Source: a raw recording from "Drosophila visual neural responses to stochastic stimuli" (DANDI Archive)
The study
The authors image motion-detection neurons in the optic lobe of living Drosophila by two-photon microscopy during visual stimulation, and alter ion channel expression in single cell types to ask how input timing affects the speed tuning of motion detection. T4 cells respond to moving light edges, T5 to dark edges.

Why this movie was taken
It is one recording of many, and was not chosen for what it shows. By its label, this female fly is a genetic control: Mi1 driver, no manipulation. T4 and T5 express GCaMP6f (brighter when calcium rises). Left: fluorescence at fixed contrast. Right: dF/F against each pixel's 25th percentile in the clip, from -51.2% (black) to +615.9% (white), so no change is dark grey; dim pixels are damped. The clip is the first 59.69 s of a longer session: 195 frames, each averaging 4 raw frames (about 0.31 s, assuming 13 Hz; the series header says 3 Hz). The session included random gratings, but stimulus type and times in this clip are not stored. Stripes or uniform flicker are probably stray stimulus light. Frames appear already motion-corrected; black margins or jumps may remain. Scale and orientation are unknown; no structures are labelled.

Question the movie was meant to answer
Does T4/T5 calcium fluorescence change during the session's first minute in this control fly, and if so, where and when?

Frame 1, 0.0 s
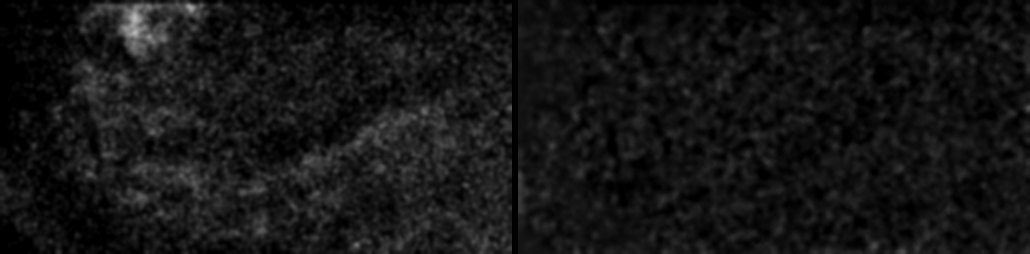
T4 and T5 are the first direction-selective cells in the fly's motion pathway. Other work shows that T4 dendrites in medulla layer 10 collect ON signals from columnar neurons such as Mi1, Tm3, Mi4 and Mi9, while T5 dendrites in the lobula collect OFF signals from Tm cells. Because these inputs arrive with different delays and signs, a T4 or T5 cell depolarises most when an edge crosses its few columns in its preferred direction. Calcium then rises, and the axons pass the signal to one of four direction-specific layers of the lobula plate. The study changes ion channels in single input types to ask whether their timing sets speed tuning; this fly carries the Mi1 driver alone, so its Mi1 timing should be normal.

At the start, T4/T5 calcium appears to be near its resting level. Resting GCaMP6f is dim, and the cells show only as a faint, broad band of neuropil with one brighter patch at its edge, which could be denser expression, cell bodies or more active terminals. The dF/F is a fine, noise-like grain everywhere, including the close-up, with no group of neurites standing out. The labels cannot tell me which neuropil is which, nor whether a stimulus is on.

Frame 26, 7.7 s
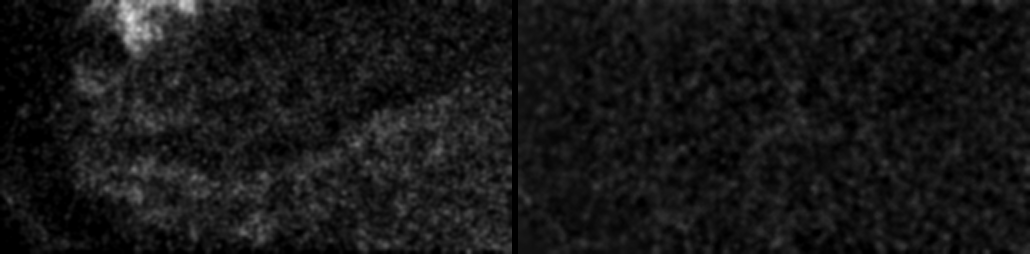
A small group of T4/T5 neurites probably had a brief calcium rise and then returned to rest. From 4.9 to 5.5 s, one short stretch of the thin neuropil layer brightens in both fluorescence and dF/F, while the rest of the band stays at noise level. By 5.8 s it has dropped out of the noise, and by 7.7 s the layer is at its starting level. A fall within a few tenths of a second fits GCaMP6f after a short depolarisation.

Because the rise is confined to part of one layer, it probably reflects cells sharing a small patch of visual space rather than a field-wide response. A tissue shift is unlikely, since the rise lasts three samples in one place while the bright patch at the edge hardly moves. The stray stimulus light stays flat and low throughout, so no large change in screen brightness drove this event. It may be spontaneous, or a response to something too small to change the overall light.

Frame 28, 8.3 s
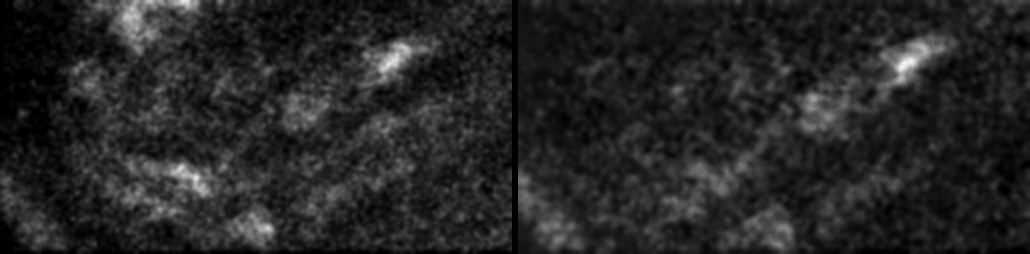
Many T4/T5 neurites now take up calcium nearly together, in a larger and more distributed response than the brief one near 5 s. By 8.0 s, dF/F has risen in two patches along the upper strip, a compact site in the lower strip and a band at the field's corner, along with a thin process that is probably an axon or a tight axon bundle. By 8.3 s, the upper strip's farther patch climbs steeply, and more neuropil joins between and beside these sites.

Near-simultaneous rises in separate strips suggest shared visual drive. From 8.3 s a faint, even lift of stray stimulus light also begins across the field, including outside the tissue, so the screen is probably brightening. If so, T4 cells, which respond to brightness increments (PMC5582866), are the likelier source. The lift is far too small and too even to produce the bright local patches. The staggered rise could reflect an edge crossing different columns, or cells with different preferred directions; two samples cannot separate these.

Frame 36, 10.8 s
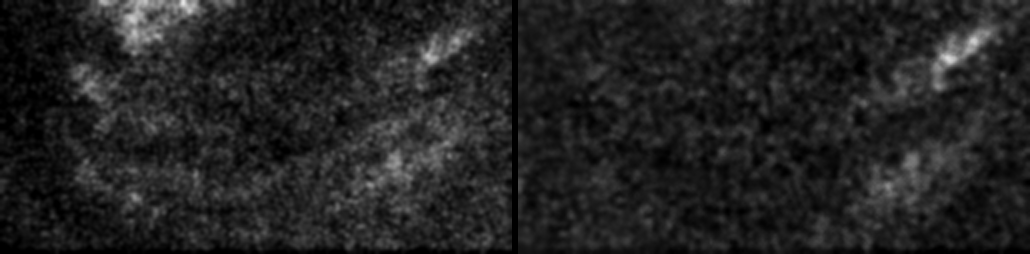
Calcium in T4/T5 is now passing from one group of neurites to the next along the strips. In the upper strip, the patch that was climbing peaks around 8.6 to 9.2 s, while its inner neighbour and the corner band fade. By 9.8 s the peak has spread out and weakened, and at 10.5 to 10.8 s a fresh segment farther out along the same strip lights up. A parallel strip behaves similarly: its inner patch fades after 9.2 s, as a stretch farther out rises by 9.2 s, holds to about 10.5 s and then begins to weaken.

T4/T5 neuropils are known to be retinotopic, so matching outward shifts in two strips fit a stimulus sweeping across successive columns, each group decaying as GCaMP6f clears. This favours the moving-edge reading of the earlier stagger, although separate local responses to changing gratings remain possible. The brightest patch stays largely in place, so wholesale tissue drift is unlikely to explain the shift.

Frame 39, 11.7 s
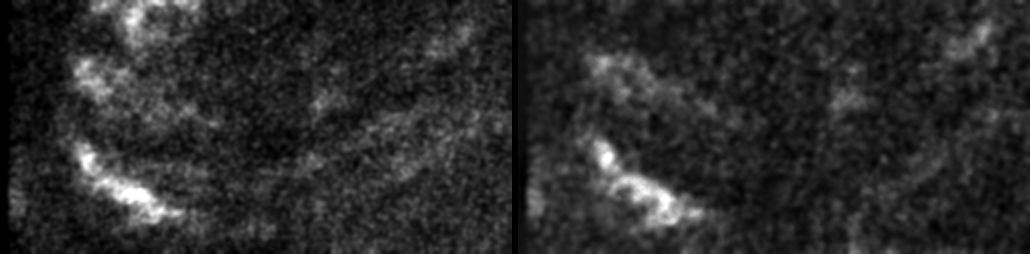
A second wave of calcium now enters T4/T5 from the opposite end of the neuropil, as the outer segments active earlier fade. Neurites at this end of two neighbouring strips begin to rise at 11.1 s and brighten sharply by 11.4 s. By 11.7 s both starting spots have dimmed, while calcium has spread along each strip toward the middle of the field, most strongly in the lower one. The thin layer that shows at rest, just inside that lower strip, stays quiet, so only one of two adjoining layers is driven.

The spread has the same heading along the tissue as the earlier shift, which strengthens the retinotopic reading. Stray stimulus light steps up again between 10.8 and 11.7 s, so the screen is probably brightening further as a bright edge crosses the columns at this end of the mapped visual field. The strips may be separate lobula plate layers or neuropils, and their unequal strength could reflect direction preference.

Some tissue movement occurs here, but a shift alone poorly explains matched, progressive rises in two strips.

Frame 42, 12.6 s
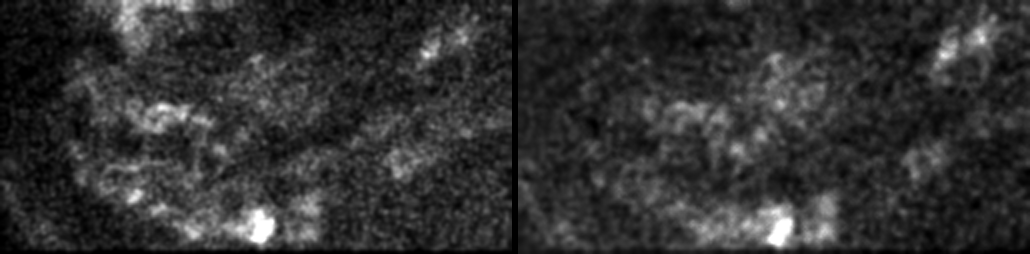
The calcium wave in T4/T5 keeps travelling along the lower strip, recruiting new neurites at its front while those behind recover. The peak leaves the starting segment by 12.0 s, reaches a compact spot well along the strip at 12.3 s, and is joined by another patch just beyond it at 12.6 s as the trailing stretch dims. This steady progress is probably successive columns being driven by a moving edge, rather than calcium spreading within single cells.

In the neighbouring strip, the starting patch fades by 12.0 s, and a weaker stretch farther in rises by 12.6 s. A third strip, at the near corner, brightens and fades in the same interval. The far-end segment, which had not fully faded, brightens again at 12.6 s. Activity at separate positions fits a grating with several edges, though independent responses remain possible. Slight tissue shift at 12.3 to 12.6 s makes the smallest, dimmest spots uncertain.

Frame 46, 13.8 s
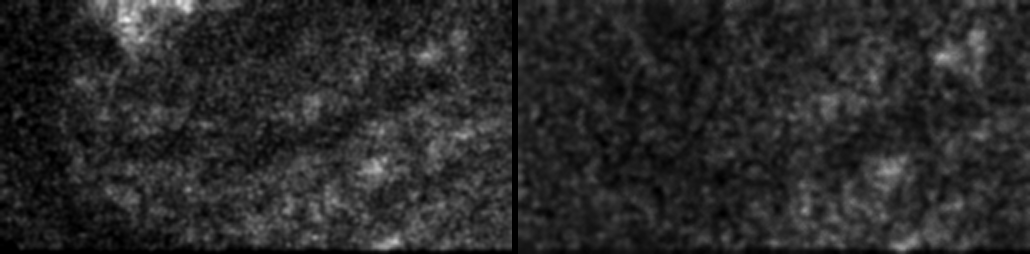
The calcium wave takes one more strong step along the lower T4/T5 strip, then most of the response collapses toward rest. The patch just beyond the earlier compact spot peaks at 12.9 s as that spot dims, and by 13.5 s both are only diffuse signal. Farther in the same direction, a weak patch appears at 13.5 s and is clearer by 13.8 s, so a smaller wave may still be reaching later columns. In the neighbouring strip, the faint mid-strip response also shifts onward as it fades.

At the far end, one segment stays active until about 13.5 s, while a thin process or narrow layer below it lights up at 12.9 to 13.2 s and then dims. Such staggered decline fits an edge leaving successive receptive fields, with calcium being cleared once drive falls. It could also mean the stimulus stopped or changed. The steep drop after 12.9 s could be partly a focal shift, although the uneven timing across sites argues against that alone.

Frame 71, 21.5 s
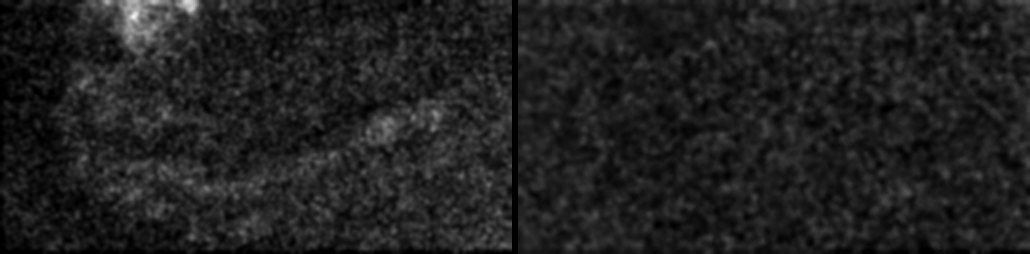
T4/T5 calcium falls back to rest and stays there, so the burst from about 8 to 14 s was a bounded episode. By 15.1 s the patches still active at 13.8 s are nearly gone, leaving at most a faint residue in the lower neuropil. That is fast enough for GCaMP6f once depolarisation stops and pumps and exchangers clear the calcium. From 16.3 to 21.5 s, no group of neurites stands clearly above noise.

The cells are silent although the stimulus light has not gone off: the even stray-light background stays at its raised level throughout this gap. The screen is therefore probably bright but unchanging, which fits cells that signal moving edges rather than brightness itself. This also lifts the dF/F grey level slightly everywhere, without any calcium rise. A focal shift is less likely to explain so long a silence, since the same neuropil outline remains visible.

The thin curved layer stays visible at rest without a sustained dF/F rise, so its brightness probably reflects dense neurites or expression. Its faint dF/F arc at 19.1 s coincides with a tissue shift and is not convincing activity.

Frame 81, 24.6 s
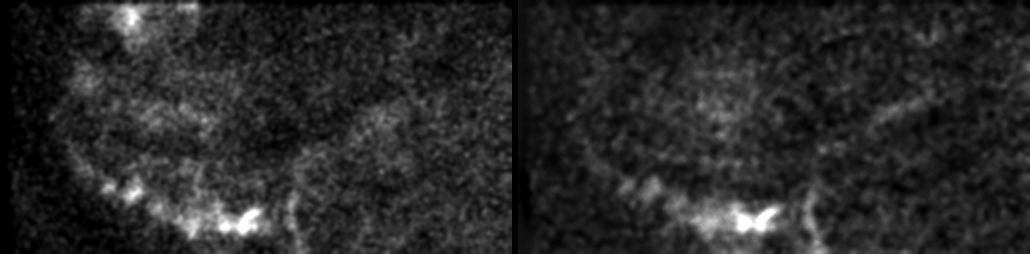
T4/T5 neurites enter a second bout of activity after about seven quiet seconds, now as the stimulus field appears to darken. The stray-light background begins to fall at about 22 s, when two diffuse patches in separate strips at the far end rise; they have almost faded by 23.1 s. A much stronger wave enters the lower strip at its near end from 23.4 s. By 24.0 s it has moved on as a row of separate bright puncta, perhaps terminals of neighbouring columns, and a weaker row rises in the strip beside it. By 24.6 s the peak lies farther along, and the first sites have dimmed.

The wave follows the same outer layer, with the same heading, as the one at 11 to 13 s, while the thin layer just inside stays weak. The earlier wave came with brightening and this one comes with darkening, so T5 is probably driving this bout and T4 the earlier one. In the lobula plate, T4 and T5 of like preference share a layer (PMC5582866). The corner band, active at 8 and 12 s, stays at rest. A thin process, probably an axon bundle, also brightens from 23.7 s.

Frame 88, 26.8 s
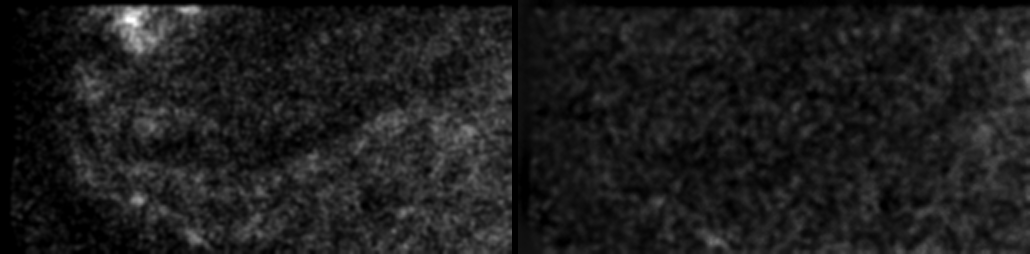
The second wave in T4/T5 completes its sweep, and calcium then falls back almost to rest. The wave takes about 1.5 s along the outer layer, from 23.7 to 25.2 s, the same pace as the wave at 11.4 to 12.9 s. In the lower strip, the peak spreads from the bright puncta to the neurites around the thin process by 24.9 s and is nearly gone by 25.8 s. In the neighbouring strip, diffuse signal gathers into a compact patch at 24.9 s, which moves onward and breaks up at 25.2 to 25.5 s. A separate patch peaks in the upper far neuropil at 25.5 s, and a group at the far edge follows until 26.5 s.

This order again fits one edge crossing successive retinotopic columns, with each group clearing its calcium within about a second. The stray light falls most steeply from 24.0 to 25.5 s and is back near its level before 8 s by the end, so the edge was probably dark and has left the field dark. The faint near-end puncta at 26.2 to 26.8 s could be residual calcium or slight tissue shift.

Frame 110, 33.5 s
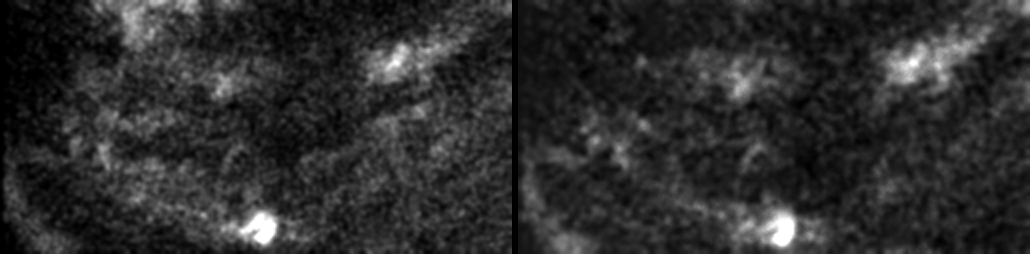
T4/T5 rest for about five seconds and then enter a third bout, with many groups of neurites loaded with calcium at once. The faint signals left at 26.8 s are gone by 28.0 s, and dF/F stays at noise level through 32.3 s while the stimulus field appears dark and steady, so these cells return to a low baseline between bouts.

The bout builds up over about a second. A stretch at the far edge of the neuropil rises at 32.6 s, and the lower strip and corner band by 32.9 s. The compact lower spot, an upper group and scattered near-end neurites follow at 33.2 s, and the outer upper patch is strong by 33.5 s. Stray light begins to lift at 33.2 s, so the screen is brightening again, as it did at 8 s, when many of the same sites responded. The return of the corner band with brightening, after it stayed silent during the darkening at 22 to 26 s, suggests that it holds ON-driven T4 neurites, perhaps dendrites in medulla layer 10. A thin curved process is also active. Measured tissue shift is slight and poorly explains strong rises in several strips.

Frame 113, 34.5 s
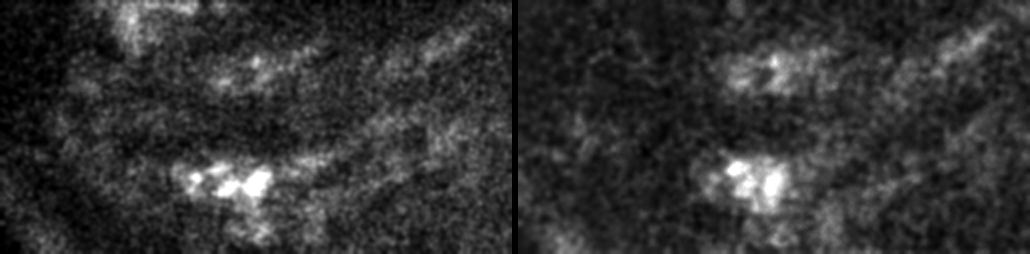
Calcium in T4/T5 moves on in the third bout, and the lower strip now responds in a second layer. In the upper strip, the inner patch strengthens at 33.8 s and extends outward by 34.2 to 34.5 s, while the far patch fades.

The lower region changes layer as well as position. The compact spot, which lies in the outer layer that carried the waves at 11 to 13 and 24 s, fades by 34.5 s. Meanwhile a mid-strip segment of the thin layer just inside it rises at 33.8 s, along with thin processes farther out. At 34.5 s a cluster of bright puncta stands in the same thin layer, nearer the end by the resting patch, as the segment weakens. These are probably terminals of neighbouring columns.

Because the farther segment rose first, an outward sweep cannot explain this. Activity in the thin layer is probably heading the other way, as expected if its cells prefer the direction opposite to those of the outer layer. The resting patch stays nearly in place, so wholesale tissue movement is an unlikely cause.

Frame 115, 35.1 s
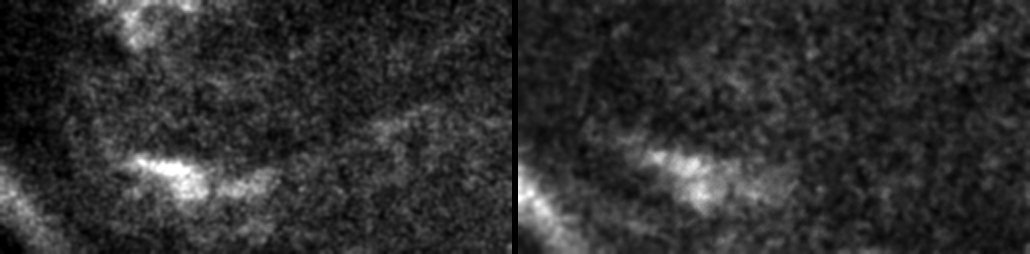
Calcium in T4/T5 now sweeps back toward the near end along the thin inner layer, against the heading of the earlier waves in the layer just outside it. The puncta active at 34.5 s are joined at 34.8 s by neurites on their near-end side. By 35.1 s the peak lies among those neurites and slightly farther on, while the first sites keep only weak signal. With the mid-strip segment at 33.8 s, this makes one continuous reverse sweep.

The outer layer, which led the outward waves, responds only weakly along the same columns. Two adjoining layers, each driven by one heading, are what lobula plate layers with opposite preferred directions should show: front-to-back and back-to-front terminals occupy layers 1 and 2, upward and downward ones layers 3 and 4 (PMC5582866). Which pair this is cannot be told. The stimulus is probably a brightening edge moving opposite to the one at 11 to 13 s. The corner band peaks at 35.1 s as its columns are reached, while the upper strip's patches are almost gone. The resting patch does not shift in the same way, so tissue movement poorly explains this sweep.

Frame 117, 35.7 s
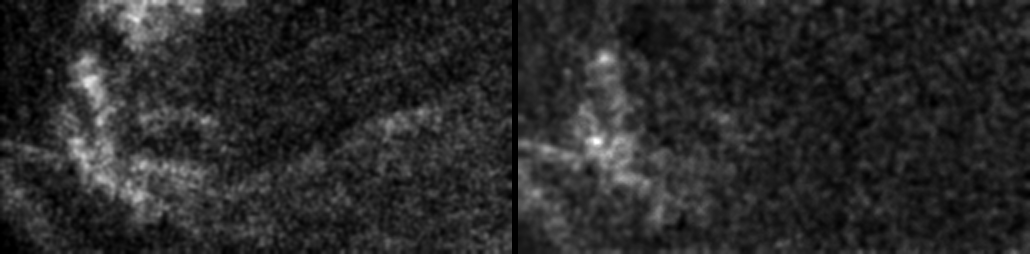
The reverse sweep in T4/T5 reaches the near end of the thin inner layer. By 35.4 s the strongest calcium lies in compact groups of neurites at that end, while the segment that peaked at 35.1 s retains only diffuse signal. The main stretch of the sweep took about 1.2 s, an even pace that fits one edge crossing successive columns, with GCaMP6f decaying behind it. The corner band also fades by 35.7 s, so its drive has probably passed.

At 35.7 s the pattern changes: signal spreads across the near end as a beaded, branching group running crosswise to the strip, and a thin process, perhaps an axon bundle, appears beside it. These could be neurites in several layers, including the end of the outer layer, reached by the same edge in the last columns of the map. The tissue shifts by a few pixels at this moment, but the rise remains after that shift is allowed for, so calcium probably contributes. A change of focus could still sharpen the branching shape.

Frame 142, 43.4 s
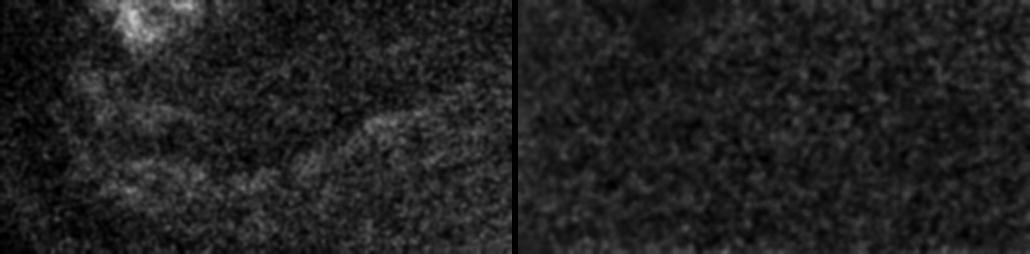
The third T4/T5 bout ends abruptly, and the cells stay near resting calcium for at least six seconds. The beaded group at the near end is weaker at 36.0 s, and by 36.6 s it and the thin process have gone from dF/F. Stepwise loss over less than a second fits drive stopping and calcium being cleared, as after the earlier bouts.

From 36.9 to 43.4 s no group of neurites stands above noise, although the resting patch and thin layer remain visible, so lost focus is an unlikely cause of the silence. Sampling every 0.3 s shows no clear transient, so spontaneous activity in these cells seems low.

The stray stimulus light stays high for the whole gap, as it did from 15 to 21 s. T4/T5 are thus quiet both when the screen appears steadily dark and when it appears steadily bright, and respond while the light level is changing. That pattern fits edges passing over their columns and argues against brightness alone as the drive.

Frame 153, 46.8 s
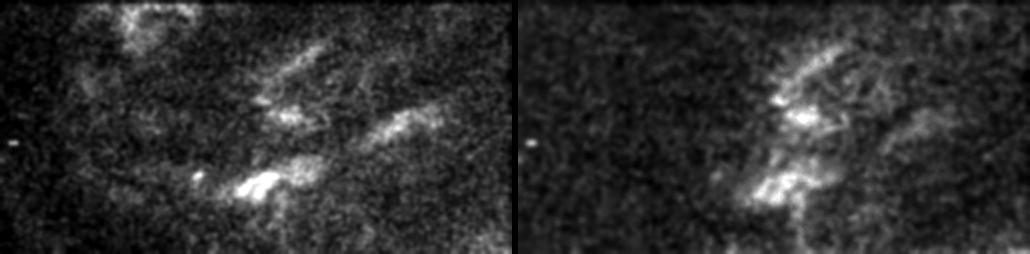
T4/T5 leave a rest of roughly nine seconds and enter a fourth bout as the stimulus field begins to darken. Calcium stays near baseline through 44.6 s; the faint arc at 44.6 s follows the resting layer during a tissue shift and is not convincing activity. From 45.2 s neurites at the edge away from the resting patch rise, and by 45.8 s the outer segment of the thin layer follows. By 46.2 s that segment and a diffuse group in the upper strip clearly respond. The corner band beside the near end stays silent, as it did in the darkening at 22 to 26 s, which again suggests ON-driven T4 neurites there.

By 46.8 s the strongest calcium lies nearer the resting patch: two upper-strip groups, a large cluster in the thin layer and a thin process beneath it, perhaps an axon bundle. The wave therefore runs along the thin inner layer toward the near end, as at 34 to 35 s and opposite to the outer-layer wave at 24 s. Stray light has been falling since about 45.5 s, so a dark edge driving T5 is the likely cause. The resting patch shows little dF/F, so tissue shift alone is unlikely.

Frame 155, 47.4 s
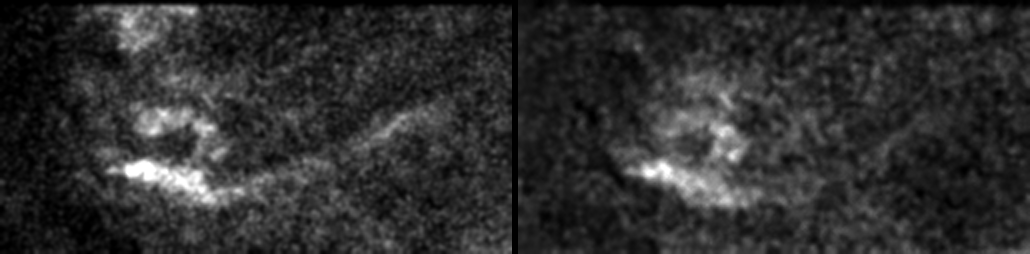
The fourth-bout wave in T4/T5 moves on along the thin layer toward the end nearer the resting patch, recruiting new neurites at its front. A compact group just ahead of the 46.8 s cluster brightens strongly by 47.1 s, while the cluster's trailing side dims. By 47.4 s the strongest calcium lies farther ahead still, with a weaker tail behind. The upper strip's two groups become diffuse by 47.1 s, and by 47.4 s curved groups, brightest at a few compact spots, are active farther in the same direction.

Progress in both strips supports one edge crossing retinotopic columns. The outer layer below, which carried the opposite wave at 24 s, now stays weak. As the light level falls in both bouts, edge direction rather than darkening alone decides which layer responds. The curved groups may be terminals in adjoining layers, or neurites where the neuropil bends. The thin layer's outer segment loses most of its dF/F but stays visible, so its drive has probably passed. The resting patch barely moves, so tissue shift cannot explain the wave.

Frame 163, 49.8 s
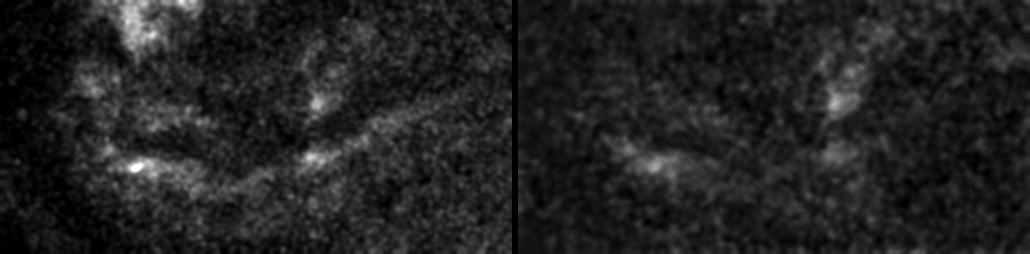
The fourth wave in T4/T5 reaches the thin layer's end near the resting patch, collapses, and is followed by a weaker new response. Calcium there peaks at 47.7 s, farther along than at 47.4 s, while the upper groups blur and dim; a group beside the resting patch peaks last, at 48.0 s. By 48.3 s only diffuse signal remains, and by 48.9 s most of the field is almost at rest. The fall of about two thirds within 0.6 s matches the rate after the third bout's sweep, so ending drive and GCaMP6f clearance can explain it, although the tissue also shifts a little.

A small group at the far edge is weakly active from 48.3 to 49.5 s. At 49.5 s, a mid-field upper group and the thin-layer segment beneath it rise, then strengthen by 49.8 s as the thin layer's near end also recovers. The stray light is still sinking, so the screen is probably still darkening, and these separated responses may reflect later parts of the stimulus over different columns. No heading is clear, because the mid-field group brightens largely in place.

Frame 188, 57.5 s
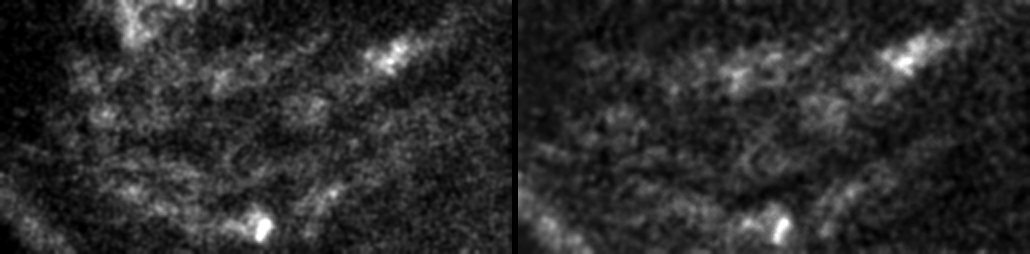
T4/T5 finish the fourth bout, rest for a few seconds, and then enter a fifth, broader one. At 51.1 s the mid-field and thin-layer groups have weakened as two patches appear at the end away from the resting patch. One of them peaks at 51.4 s and fades in place by 52.9 s, so local drive to those columns explains it as well as a passing edge. The same patch flickers once more at 54.5 s and decays within 0.6 s, perhaps spontaneously; otherwise the neurites rest from 53.2 to 56.3 s, while the stray light is back at its low level.

As the light begins to rise again, the lower strip, an upper inner group and the corner band respond by 56.9 s. The outer upper patch and compact lower spot follow strongly at 57.2 to 57.5 s, with a thin curved process. This resembles the brightening responses at 8 to 9 s and 33 s, so a similar bright edge probably drives the same columns, with T4 the likelier source. The corner band has now responded in all three brightening episodes and in neither darkening one. The resting patch looks altered, so a focal shift may reshape the finer detail.

